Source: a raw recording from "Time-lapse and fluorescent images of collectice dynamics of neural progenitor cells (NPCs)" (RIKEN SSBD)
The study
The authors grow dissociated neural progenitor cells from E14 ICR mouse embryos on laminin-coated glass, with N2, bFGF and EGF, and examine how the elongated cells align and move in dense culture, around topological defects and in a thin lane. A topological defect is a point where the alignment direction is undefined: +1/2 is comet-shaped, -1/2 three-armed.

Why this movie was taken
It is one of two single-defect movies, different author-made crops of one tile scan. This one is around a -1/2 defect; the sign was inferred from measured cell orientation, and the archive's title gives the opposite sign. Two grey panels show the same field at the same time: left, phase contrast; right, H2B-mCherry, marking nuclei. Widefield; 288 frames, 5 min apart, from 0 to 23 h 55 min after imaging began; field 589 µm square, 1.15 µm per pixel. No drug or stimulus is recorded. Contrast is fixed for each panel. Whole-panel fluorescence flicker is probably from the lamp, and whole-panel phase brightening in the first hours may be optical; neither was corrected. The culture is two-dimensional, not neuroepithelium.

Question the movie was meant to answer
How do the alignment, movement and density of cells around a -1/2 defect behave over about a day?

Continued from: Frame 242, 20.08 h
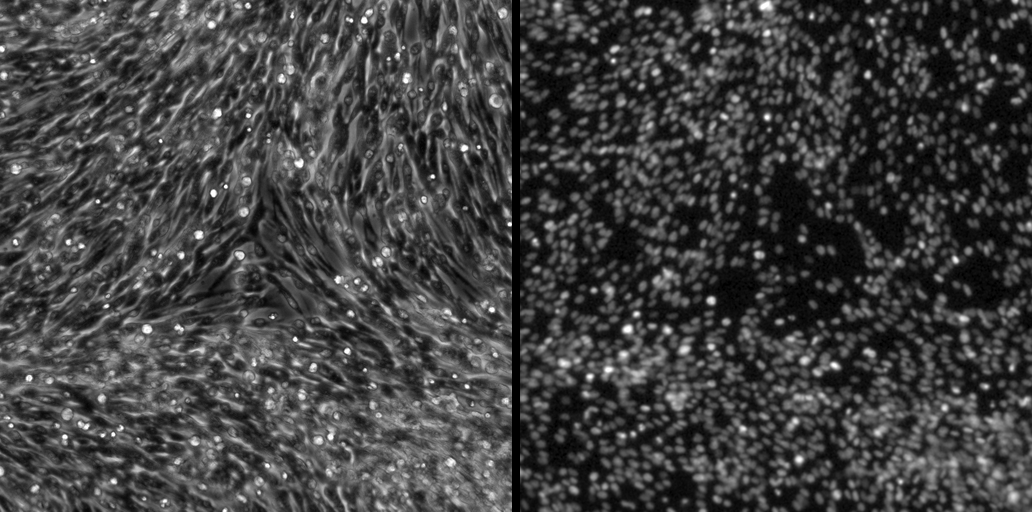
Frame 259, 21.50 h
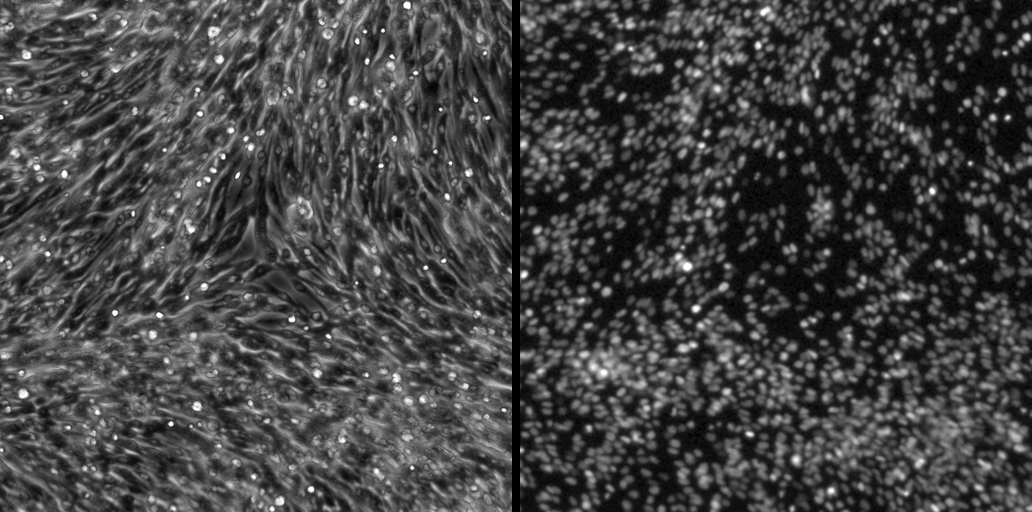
The progenitors keep the -1/2 core thin by shifting its openings rather than sealing them. Cells cover the smooth patches at the lower left and lower right, but by 20.83 h a triangular one opens at the junction, about 50 µm wide at 21.00 h. Crosswise cells then arch beneath it, and by 21.50 h it narrows to a sliver while a second patch widens to its lower right. Probably pulling along three arms keeps reopening the point where no alignment fits.

H2B-mCherry nuclei return to the lower-left void, and within 80 µm of the core they rise from about 26 to 30 per 10,000 µm², still only two thirds of the field average, so realignment covers space faster than it restores density. The bright nucleus that had descended left of the core turns back after 20.25 h and climbs more than 90 µm by 21.50 h, retracing its path at up to about 100 µm/h. A single progenitor thus reverses along the local axis, so its earlier descent was not one-way escape. Right of the core, a tight nuclear cluster coincides with a rounded, granular mass at 21.50 h, perhaps piled-up or dying cells.

Nuclei crowd and brighten in the band below and left from 20.83 h, probably by overlapping, while the lower-right mound spreads further. The upper right stream also thins, so low density remains not exclusive to the defect.

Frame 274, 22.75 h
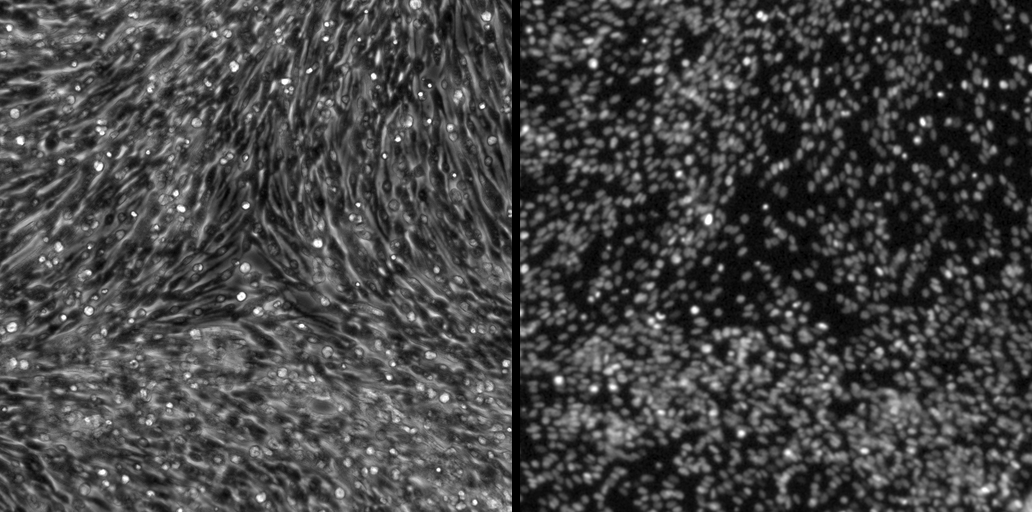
The progenitors cover the openings at the -1/2 core again, while nuclei remain sparse. The upper sliver closes by 21.92 h, but the patch at its lower right widens at first, is partly covered, and is visible again at 22.33–22.50 h. By 22.75 h it has narrowed under long parallel cells, leaving a small triangle at the junction. H2B-mCherry remains depleted in the corridor above and along the lower-right arm, next to a dense left stream, so stretching and realignment probably restore cover faster than cells restore density.

The cluster right of the core disperses by 21.92 h and its granular mass disappears, favouring transient piling over the dying cells I suggested. Left of the core, the bright nucleus that reversed keeps climbing, another 60 µm or so along the local axis and back toward the level of the junction. Below the junction, a hazy, rounded patch forms from 22.33 h beneath arching cells, probably another overlap within the crowded band.

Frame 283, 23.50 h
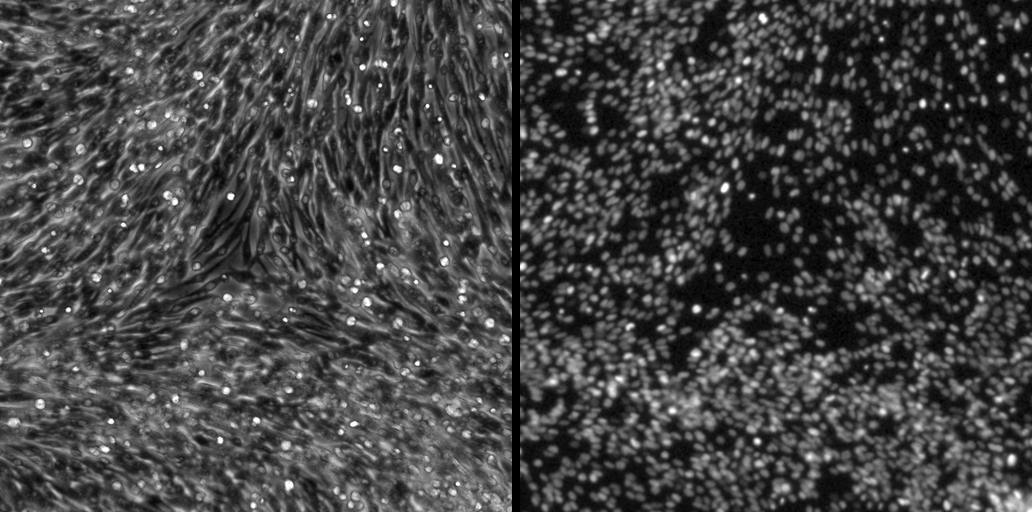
The progenitors reopen the -1/2 core once more and then stretch over it without refilling it. The small triangle at the junction widens by 23.17-23.25 h, but from 23.33 h dark, upright cells reach across it. By 23.50 h they span broad, smooth neighbours, with only slits and a small patch left uncovered, as expected of a few well-spread cells under tension from the arms. H2B-mCherry nuclei meanwhile clear more completely from the area just above the junction, and the lower-right arm keeps its void.

The bright nucleus left of the core climbs another 40 µm or so, fastest at first, along the local axis beside the void rather than into it. The hazy patch below the junction gives way to crosswise cells by 23.25 h, supporting brief overlap, although nuclei stay crowded there.

The upper right stream also thins as its cells lengthen. Near the end of the day, then, the core is persistently but not uniquely sparse. Its density within 80 µm stays near 30 nuclei per 10,000 µm², and nuclei around it show no clear net drift outward or inward, so the outward phases seen earlier are not continuing.

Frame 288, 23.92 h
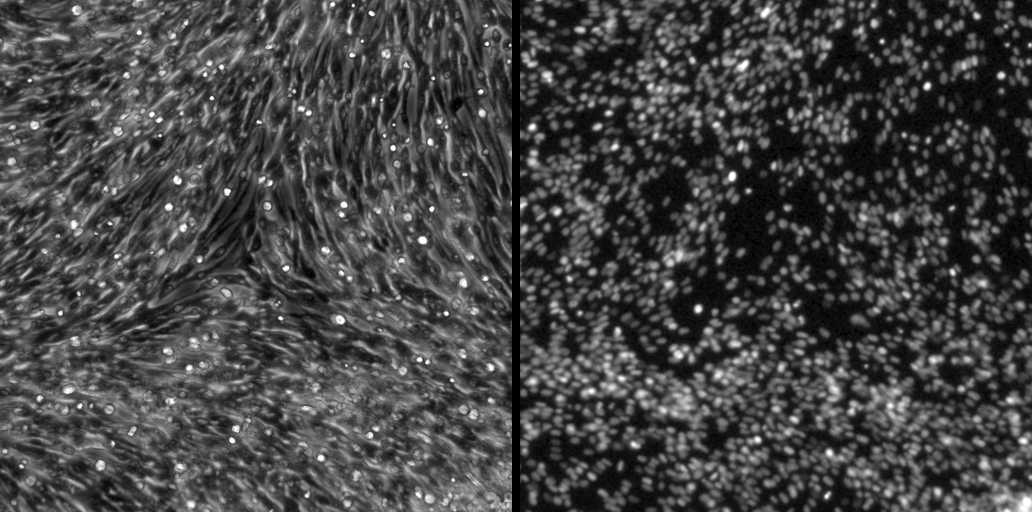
The progenitors keep the -1/2 core covered by a few broad, dark cells to the end of the recording, without restoring cell density. The upright cells that reached across it remain in place, and the slit between them narrows while the three-way orientation persists. H2B-mCherry nuclei stay absent from a compact area just above the junction. The lower-right void shrinks to a narrower strip as long cells extend along that arm, so cover and nuclei recover partly there but not at the core.

The bright nucleus left of the core climbs only about 15 µm, slower than before, and the one near the lower-left arm stays put. A small void also becomes clearer in the left stream, and the upper right remains sparse, while the band below stays crowded.

Over the day, this -1/2 core drifts and repeatedly opens and closes, yet usually stays thin beside dense neighbours. Its density ends near where it began, about 30 nuclei per 10,000 µm² within 80 µm, while the whole field rises from 32 to 45. The core thus mainly fails to gain the cells that fill the rest of the sheet. Outward drift occurs in phases, around 6–9 h and 12–16 h, separated by inflow, so intermittent outflow is a likely contributor; unequal division and cell loss remain uncounted.

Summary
Neural progenitors crawl on laminin along their long axes and align with crowded neighbours, so streams of different orientation frustrate one another where they meet. Between 0.33 and 1.42 h, spreading cells closed most of the original gap, and by about 5 h they formed a nearly confluent sheet around a three-armed junction; a +1/2 defect to its lower left left the field by about 8–9 h. Over the day countable nuclei rose from about 1,100 to 1,560. The core did not share this: within 80 µm of the junction density fell from about 30 to 23 nuclei per 10,000 µm² by 9–10 h, partly recovered by 12–13 h, then stayed near 25–31 while the field reached 45. A smooth opening formed there by 8.25–9.25 h, was covered by 10.42 h, and reopened in later cycles, including a clean-edged hole of about 2,600 µm² at 17.92–18.67 h that closed by 20.08 h. Below the junction, crosswise cells streamed leftward for most of the day, at 10–30 µm/h around 6–18 h, with a minority moving right, and packed into a transient ridge at 11.17–11.58 h. The three-way orientation shifted about 40–50 µm early, then stayed within tens of µm to 23.92 h. Traction along the three arms probably stretches the core, but force was not measured.

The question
The movie answers much of it for one defect. Alignment is clear: three orientations meet throughout, most sharply at 16.33, 20.08 and 23.92 h. Density is clear: from 6 h the core averages about two thirds of the field, lower than nearly all other sites of that size. Movement is intermittent: nuclei around the core drift outward at about 4–5 µm/h at 6–9 h and 12–16 h, inward at about 4 µm/h at 9–12 h, and show no net drift after 20 h. Over the whole day the outward drift is about 1 µm/h, no more than at random sites. Single cells reverse: one bright nucleus descended the left stream until about 19 h, then climbed back. The companion +1/2 movie shows the opposite, with density up to 1.27 times its field and inward drift of about 3–5 µm/h. That contrast fits depletion at negative defects, which earlier work on neural progenitors attributes to collective migration [PMC10372565]. Death and division remain alternatives: glioma cultures show about 30% more apoptosis and 11% lower density at -1/2 defects [PMC12247727]. One defect of each sign cannot exclude them.

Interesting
1. Openings at the core recur, and cells cover them faster than nuclei return. Tension may tear and re-stretch a thin sheet. I am confident of the recurrence, but not of the cause or whether bare laminin is exposed. Membrane labelling, traction force microscopy and low-dose blebbistatin could test this.

2. Nuclei overlap and cells turn hazy in the ridge (11.17–11.58 h) and the lower-right mound (about 17.0–18.1 h), and both then loosen. Both lie in the leftward crosswise stream, so convergence there may pile cells up. Other work reports that extruded neural progenitors form mounds rather than a well-developed second layer [PMC10019763]. Confidence is moderate, because widefield cannot separate layers. Confocal stacks with sparse labelling could show whether cells climb and re-enter.

3. In the right arm, alignment and crowding move oppositely after 6 h: spindles are most parallel near 15 h, at about 23 nuclei per 10,000 µm², and lose alignment as density rises to about 42 by 23 h. Lower density may permit elongation and strengthen alignment, or stretching may cause both. The association is fairly clear (hourly correlation about -0.8), its direction unknown. Plating at graded densities, with and without contractility inhibition, while measuring shape and marking differentiation (Sox2, Tuj1), could separate crowding, tension and fate change.

